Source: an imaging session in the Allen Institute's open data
# One putative interneuron earns the water, and half its neighbours tend to rise with it

For fifteen minutes, a mouse's water depended on a single neuron in its motor cortex. The experimenter had picked a cell thought to be inhibitory. The name suggests a cell that rises when its neighbours fall. This one rose with more than half of them, and it followed the rest of the population about as closely as any of the 483 cells in view.

The mouse won 83 of 97 trials using a collective burst that its cortex also produced at rest. As the task got harder, the bursts grew, more in the rewarded cell than in most of its neighbours. Meanwhile they lost their timing. Optical stimulation revealed something else: a different cell that responded when any one of 19 others was stimulated.

## The circuit and the experiment

Layer 2/3 of motor cortex contains excitatory pyramidal cells and a minority of inhibitory interneurons. Pyramidal cells usually affect each other weakly. Many interneurons collect input from numerous nearby pyramidal cells and return inhibition to them, so local excitation and inhibition tend to rise together.

The mouse was a ten-month-old female, head-fixed under a two-photon microscope focused 170 micrometres deep in primary motor cortex. A transgene supplied a calcium indicator and the light-gated channel ChRmine to a lineage of excitatory cells. A virus added a second calcium indicator without regard to cell class, so interneurons could be seen too. Activity is given here as the percentage rise in a cell's fluorescence, an indirect measure of firing. The inhibitory identity of the rewarded neuron, called the conditioned cell, rests on the experimenter's note alone.

Each trial began with a tone and a water spout out of reach. Whenever the conditioned cell exceeded a threshold, the spout stepped closer, and it stepped faster for stronger activity. If it arrived within ten seconds, a lick released water. Three to four minutes of rest were recorded on each side of the task. Licks were measured, but no record of other body movements or of arousal was available.

In published work on this task, mice improved within tens of trials and the change was sparse. In the last second before water, the conditioned cell typically gained more activity than 86% of cells, while most changed little (Daie and colleagues, 2026 preprint, PMC12991118).

## The conditioned cell bursts with a crowd

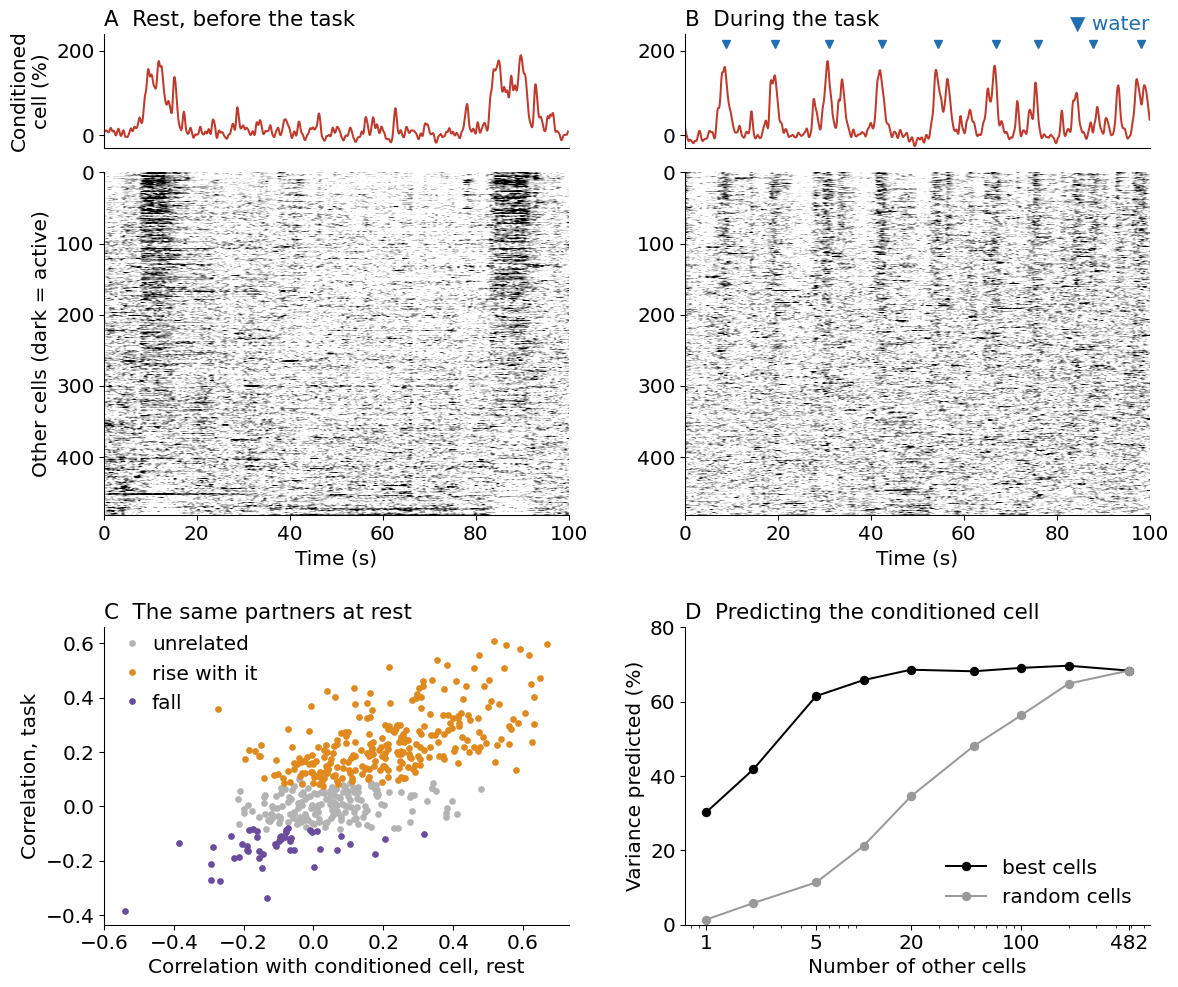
The conditioned cell worked in bursts, counted here when they rose at least 60% above baseline. It produced 143 during the task, with a median length of 1.9 seconds and a median peak of 123%. They appear as stripes through the population (panel B). Of the other 482 cells, 262 (54%) rose and fell with it more than chance allows. These are its partners. Another 47 (10%) moved in the opposite direction. Most links were modest. Only 62 cells had a correlation above 0.3, and in a typical single burst about 12% of cells clearly exceeded their usual fluctuations, against 5% by chance. Even so, the conditioned cell's average correlation with all other cells was 0.12, four times that of the typical cell and among the five highest in the field. Its unusually clean signal contributes to this, but the typical value among the 50 cleanest cells was only 0.04.

The neighbours carried most of its signal (panel D). On held-out stretches of the recording, the best single neighbour predicted up to 30% of its variance, the best five 62%, and all of them together 68%. Randomly chosen cells were less efficient: 20 gave 35% and 100 gave 56%. With the 50 best cells removed, the remainder still gave 56%. The signal that moved the spout was therefore concentrated in a few cells and repeated weakly in many.

The conditioned cell did not measurably lead the crowd. It and its partners reached half of their rise within about a tenth of a second of each other. The opposed cells fell about 0.2 seconds later, which would fit inhibition, although calcium signals always fall more slowly than they rise.

Stray light from surrounding fibres does not explain the stripes, though small shifts of the brain could contribute to the weakest links. Early in a burst the cell's raw fluorescence rose 57% while its surroundings rose 2%, and 245 partners remained when that background was subtracted in full. Nor does drinking explain them. Bursts began a median of 1.7 seconds before the next lick. The 33 isolated bursts with no licking recruited much the same cells as rewarded bursts (correlation between the two patterns, 0.72).

One plausible mechanism is pooling. A cell that sums many weak, partly correlated inputs will report their common component better than any one of them does. That suits an interneuron, though shared input from outside the area could give the same picture.

## The burst was already there at rest

At rest, with no tones and no trials, the same cells burst together, twice for eight or nine seconds (panel A). A cell's coupling to the conditioned cell at rest predicted its coupling in the task, with a correlation of 0.67 across cells (panel C). Those two long bursts supply much of the match, but the second rest matched equally well. The relationship between the conditioned cell and its neighbours during the first rest was enough to predict 51% of its variance in the task that followed. At rest it was already in the top 5% of cells for coupling to the population.

The task barely extended the cell's range. The level it exceeded for 1% of the time was 164% during the first rest and 165% during the task. The main difference was how often it burst: four to five times a minute before the task, 9.3 during it and 2.8 afterwards. The rate was already about ten a minute in the first ten trials.

The mouse thus seems to have called up an existing state of the circuit more often, although any earlier training could have shaped that state. My guess is that it accompanies a body movement or a surge of arousal, since it is abrupt, widespread and seconds long. If so, the mouse may have solved the task by fidgeting. These data cannot distinguish that from a purely internal command.

## Later bursts were larger, and the partners shared some of the growth

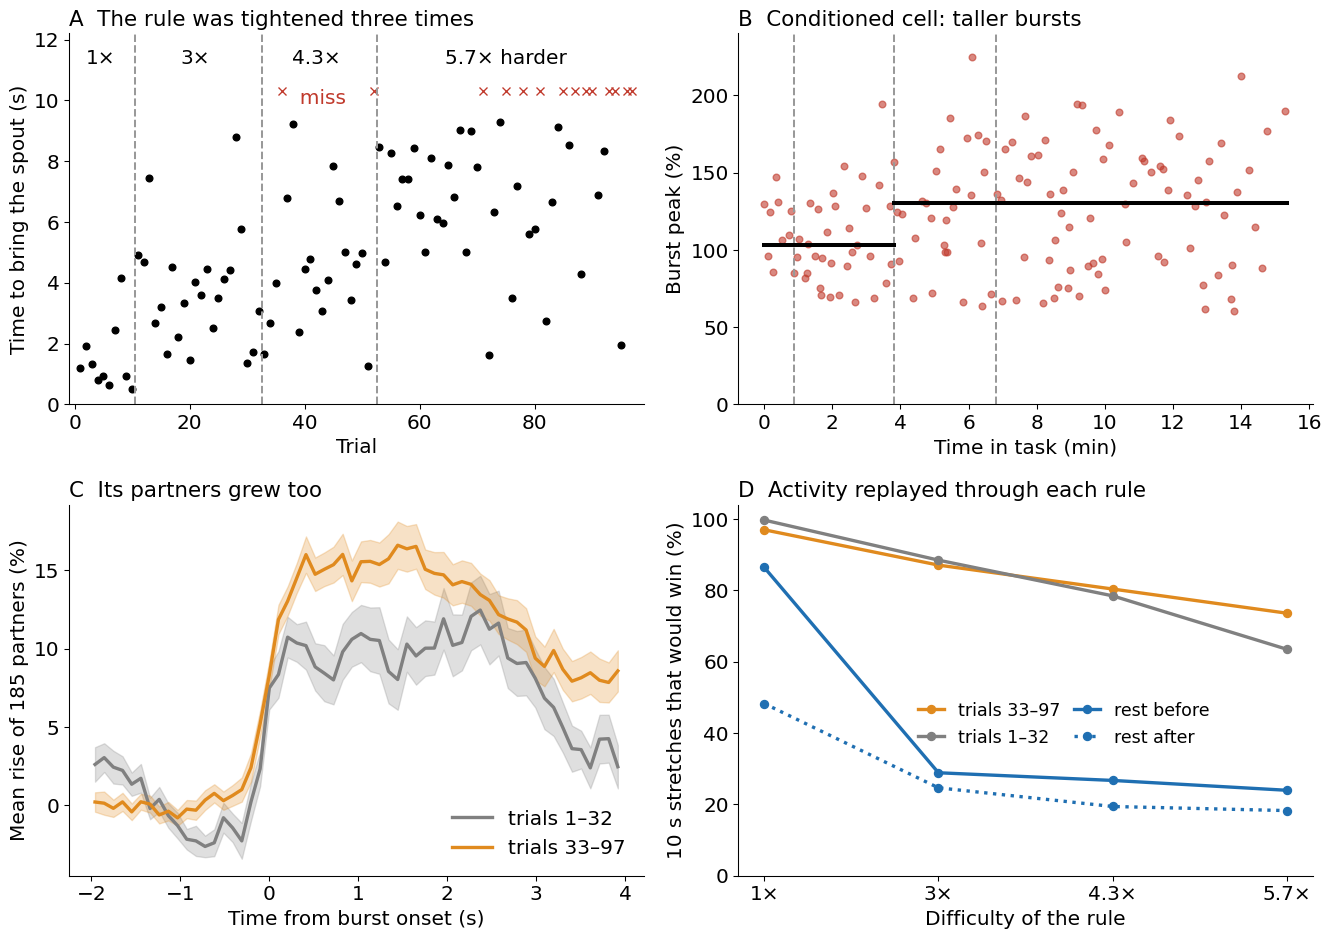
The opening rule was generous. The mouse won its first ten trials, bringing the spout in a median of 1.1 seconds. The experimenter then weakened the link between activity and spout speed at trials 11, 33 and 53, until the same advance required 5.7 times as much activity above threshold (panel A). Under the final rule, successful trials took a median of 6.8 seconds and 33 of 45 were won. Rewards fell from 11.4 to 3.9 a minute. That decline is largely imposed by the rule.

The conditioned cell did change (panel B). Comparing trials 1–32 with trials 33–97, a division chosen by eye, its median burst peak rose from 103% to 130%. Bursts also became less frequent, 8.7 a minute against 11.1, so the cell's average activity rose only from 28% to 33%. Its baseline brightness was steady after the first minute, which argues against optical drift. The first and steepest tightening brought no growth, so time in the task may have mattered as much as the rule.

Some of the growth was shared (panel C). Consider the 185 cells that were clearly coupled to the conditioned cell in the first rest. The gap between their activity during bursts and between bursts widened from 8.4% to 14.5%, and it widened in three quarters of them. About a third or more of that came from quieter pauses, and their average activity did not rise. For the conditioned cell the same gap went from 68% to 82%, almost wholly through larger bursts. Relative to each cell's own variability, its increase was about twice that of the typical cell in this group and ranked 94th of 483.

In the last second before the spout arrived, the conditioned cell stood out more. Its activity rose from 67% to 111%, the seventh largest increase in the field, so by the published measure this session looks like selective learning. But this second is picked out by the cell's own activity, and a harder rule makes it fall more often on a large burst. In a replay, neither the later activity under the opening rule nor the early activity under the final rule gives any rise. The increase needed both the taller bursts and a rule that selected them.

My guess is that a common drive became stronger, and the tightly coupled conditioned cell showed it more than most. Its own inputs may also have changed. Whether the growth reflects learning or just greater effort is unknown.

## Engagement mattered more than improvement

Replaying recorded activity through each rule shows what these changes were worth (panel D). The replay reproduces 93 of the 97 real outcomes.

Under the opening rule, 86% of ten-second stretches from the first rest would have earned water. The perfect start therefore required almost nothing of the mouse. The final rule was a real test: only 24% of stretches from the first rest and 18% from the second would have won. Activity from trials 1–32 would have won 63%, and activity from trials 33–97 would have won 74%, reaching about 85% in trials 53–74 before falling back.

Most of the advantage over rest was thus present in the first four minutes, and the later gain was smaller and temporary. The spout accumulates activity, so fewer bursts partly offset larger ones. The replay cannot show how the mouse would have reacted to a different rule.

## The bursts came loose from the tone

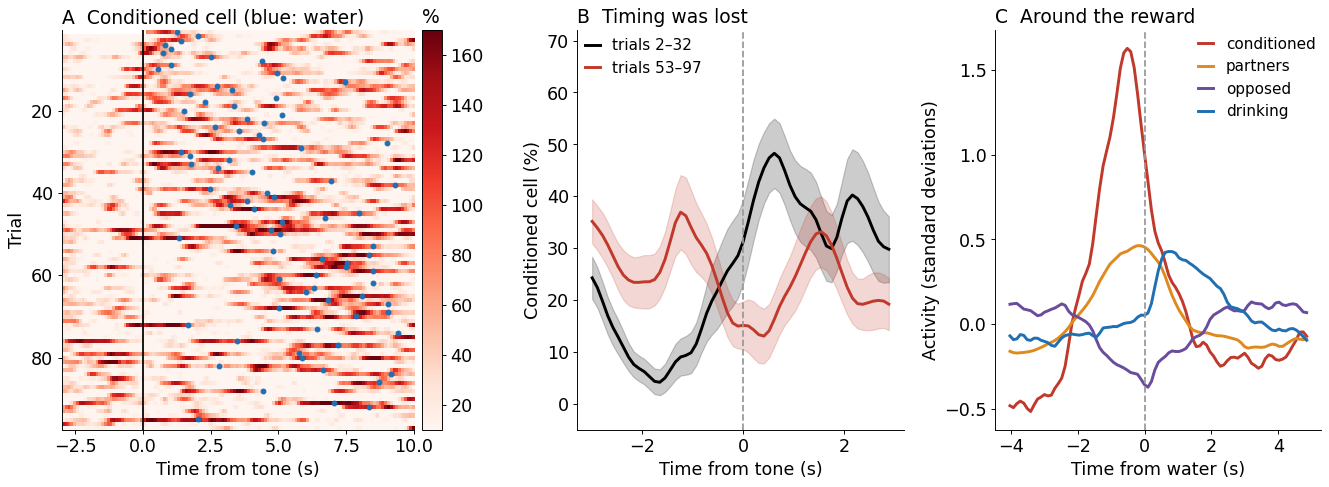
Early on, bursts arrived when they were useful (panels A and B). In trials 2–32, a burst began within one second either side of the tone on 21 of 31 trials, or 68%, against 37% expected by chance. Seven of these began more than a third of a second before the tone, so they were not reactions to it. In trials 53–97 the count was 9 of 45, or 20%, against 28% by chance. The median wait for a burst lengthened from about 0.3 seconds to more than three. Under the final rule, trials started at random moments would have been won as often as the real ones, 74% against 73%.

The early timing may have been anticipation, because the tone came predictably, about 3.7 seconds after the previous water. It may also have been a coincidence of rhythms. Bursts were separated by pauses of about three seconds, and after water a new trial could not start until the cell had gone quiet, so the next burst would tend to land near the next tone. Late in the task the tone still came about four seconds after water, but the cell's wait from water to its next burst had doubled, from four seconds to eight.

Performance finally sagged with no further change of rule. The mouse won 21 of the first 22 trials at the hardest setting and 12 of the last 23, the final one cut short. The conditioned cell was no less active: its average was 32% in both periods, and its bursts stayed just as tall, with median peaks of 130% and then 138%. Their rate fell from 10.0 to 7.0 a minute, a drop within chance for so few bursts. But the activity came in longer clumps, separated by silences of up to 23 seconds, so some trials got too little. The mouse still licked about 13 times per reward and just as promptly. Satiety or fatigue is a reasonable guess, as rewards were enlarged near trial 63.

## Few cells follow the tone, some follow drinking, and a fifth follow nothing

The tone itself left little trace. Only 18 of the 482 other cells changed in the second after it, where about five would by chance. In the early trials 28 cells rose after the tone, and 20 of them were burst partners. In the late trials no more than a handful did. What looked like a sensory response was probably the burst arriving on time.

Water marked a handover (panel C). In the second before it, 204 cells were more active than usual, and 196 of them were partners. The conditioned cell peaked half a second before the water, as expected of the cell that brought it, and then fell steeply. During drinking, 98 cells were below their usual level and 82 were above it. Of the latter, 36 had shown no rise during the approach, and this group peaked 0.7 seconds after the water. They could signal tongue movement, taste or reward, which occurred together here.

Licking could be read from the population, but it was spread more thinly than the burst. Given one moment with licking and one without, all the cells together picked the right one 92% of the time in held-out data, where chance is 50%. The best single cell scored 68%. The best ten scored 84%, as did 50 cells taken at random.

Ninety-six cells (20%) showed no detectable relation to tone, approach, drinking or the conditioned cell. About half of them had the lopsided traces of cells that fire occasional large events, so they were probably not silent. The fraction is best read as an upper limit, since only 7 of the 108 cells with the clearest signals were among them.

## One cell follows many single neighbours

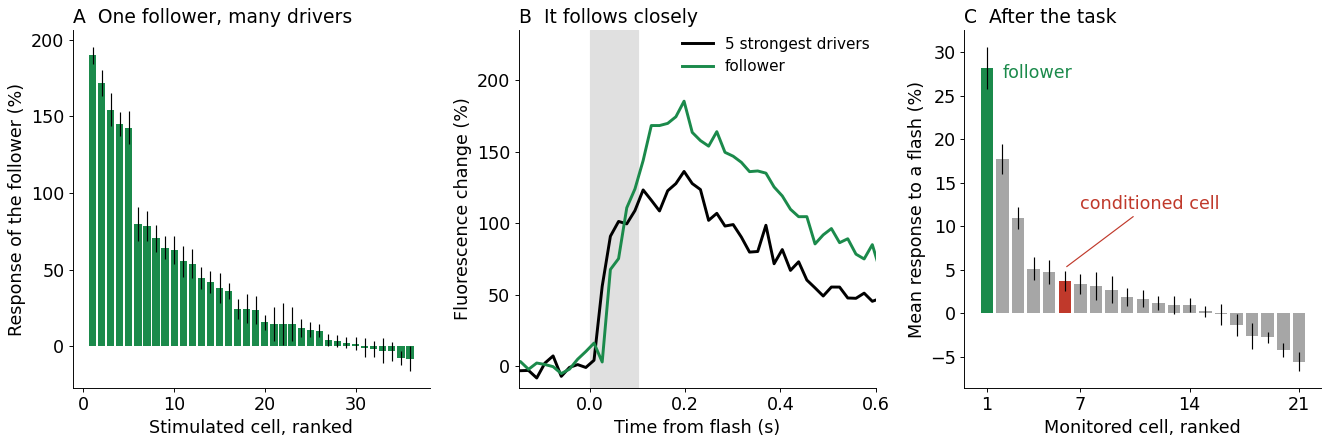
Before and after the task, a second laser stimulated 50 presumed pyramidal cells one at a time, with flashes lasting about a tenth of a second. Few cells could be monitored, and the target of each flash had to be inferred from which cell lit up.

Before the task, the typical target rose about 116% on its own flashes and hardly at all on the others. Averaged over all 927 usable flashes, its response was 1.4%. One cell among the 50 averaged 39%, whereas the next highest averaged 8%. Of 36 identifiable targets, 19 raised this follower by more than 20%. Five raised it by 143% to 190%, and ten did essentially nothing (panel A). These preferences were almost identical on alternate repeats (correlation 0.97), which argues against a general reaction to the flash. The follower rose within a few hundredths of a second of its strongest drivers (panel B), while light from the flash still blurred finer timing.

After the task, 21 cells were monitored, now including the conditioned cell (panel C). The follower again responded strongly, averaging 28%, and two other cells averaged 18% and 11%. Three cells dimmed by 3% to 6%, as they would if the flash had recruited inhibition. Averaged over all targets, the conditioned cell rose by only about 4%.

All three strong responders had burst with the conditioned cell during the task, at correlations of 0.52 to 0.73. But so had one of the cells that dimmed, at 0.62. Cells that look alike during behaviour can therefore respond in opposite ways to a local input.

Other work shows that reliable followers of a single pyramidal cell are rare, about 2% of neighbours or fewer in visual cortex (Frontiers in Neural Circuits, 2018, PMC5911487). Interneurons can be exceptions. A single excitatory input can make a parvalbumin interneuron fire in the living mouse (Nature Communications, 2018, PMC5906477), and brief pyramidal bursts recruit Martinotti interneurons in layer 5 (PLoS Biology, 2010, PMC2935452). The visual cortex study, however, found no followers among its labelled interneurons.

My guess is that the follower is an interneuron receiving strong converging synapses. Against this, it had been chosen as a pyramidal target, so it may carry the light-gated channel and could have caught stray light aimed at close neighbours. Cell positions were not available to test that. The large number of drivers favours synapses. The conditioned cell's weak response limits the pooling account, too: it may need many pyramidal cells active at once, draw on cells that were not stimulated, or take its drive from elsewhere.

## What this session adds

In this one mouse, controlling a putative interneuron meant calling up a burst that it already shared, mostly weakly, with half of the cells in view. Over the session that burst grew, became less frequent and lost its timing. One cell in one session cannot show that interneurons are generally controlled this way. It does suggest a testable idea, that a neuron tightly tied to its neighbours can be controlled at once, through a state its circuit already has.

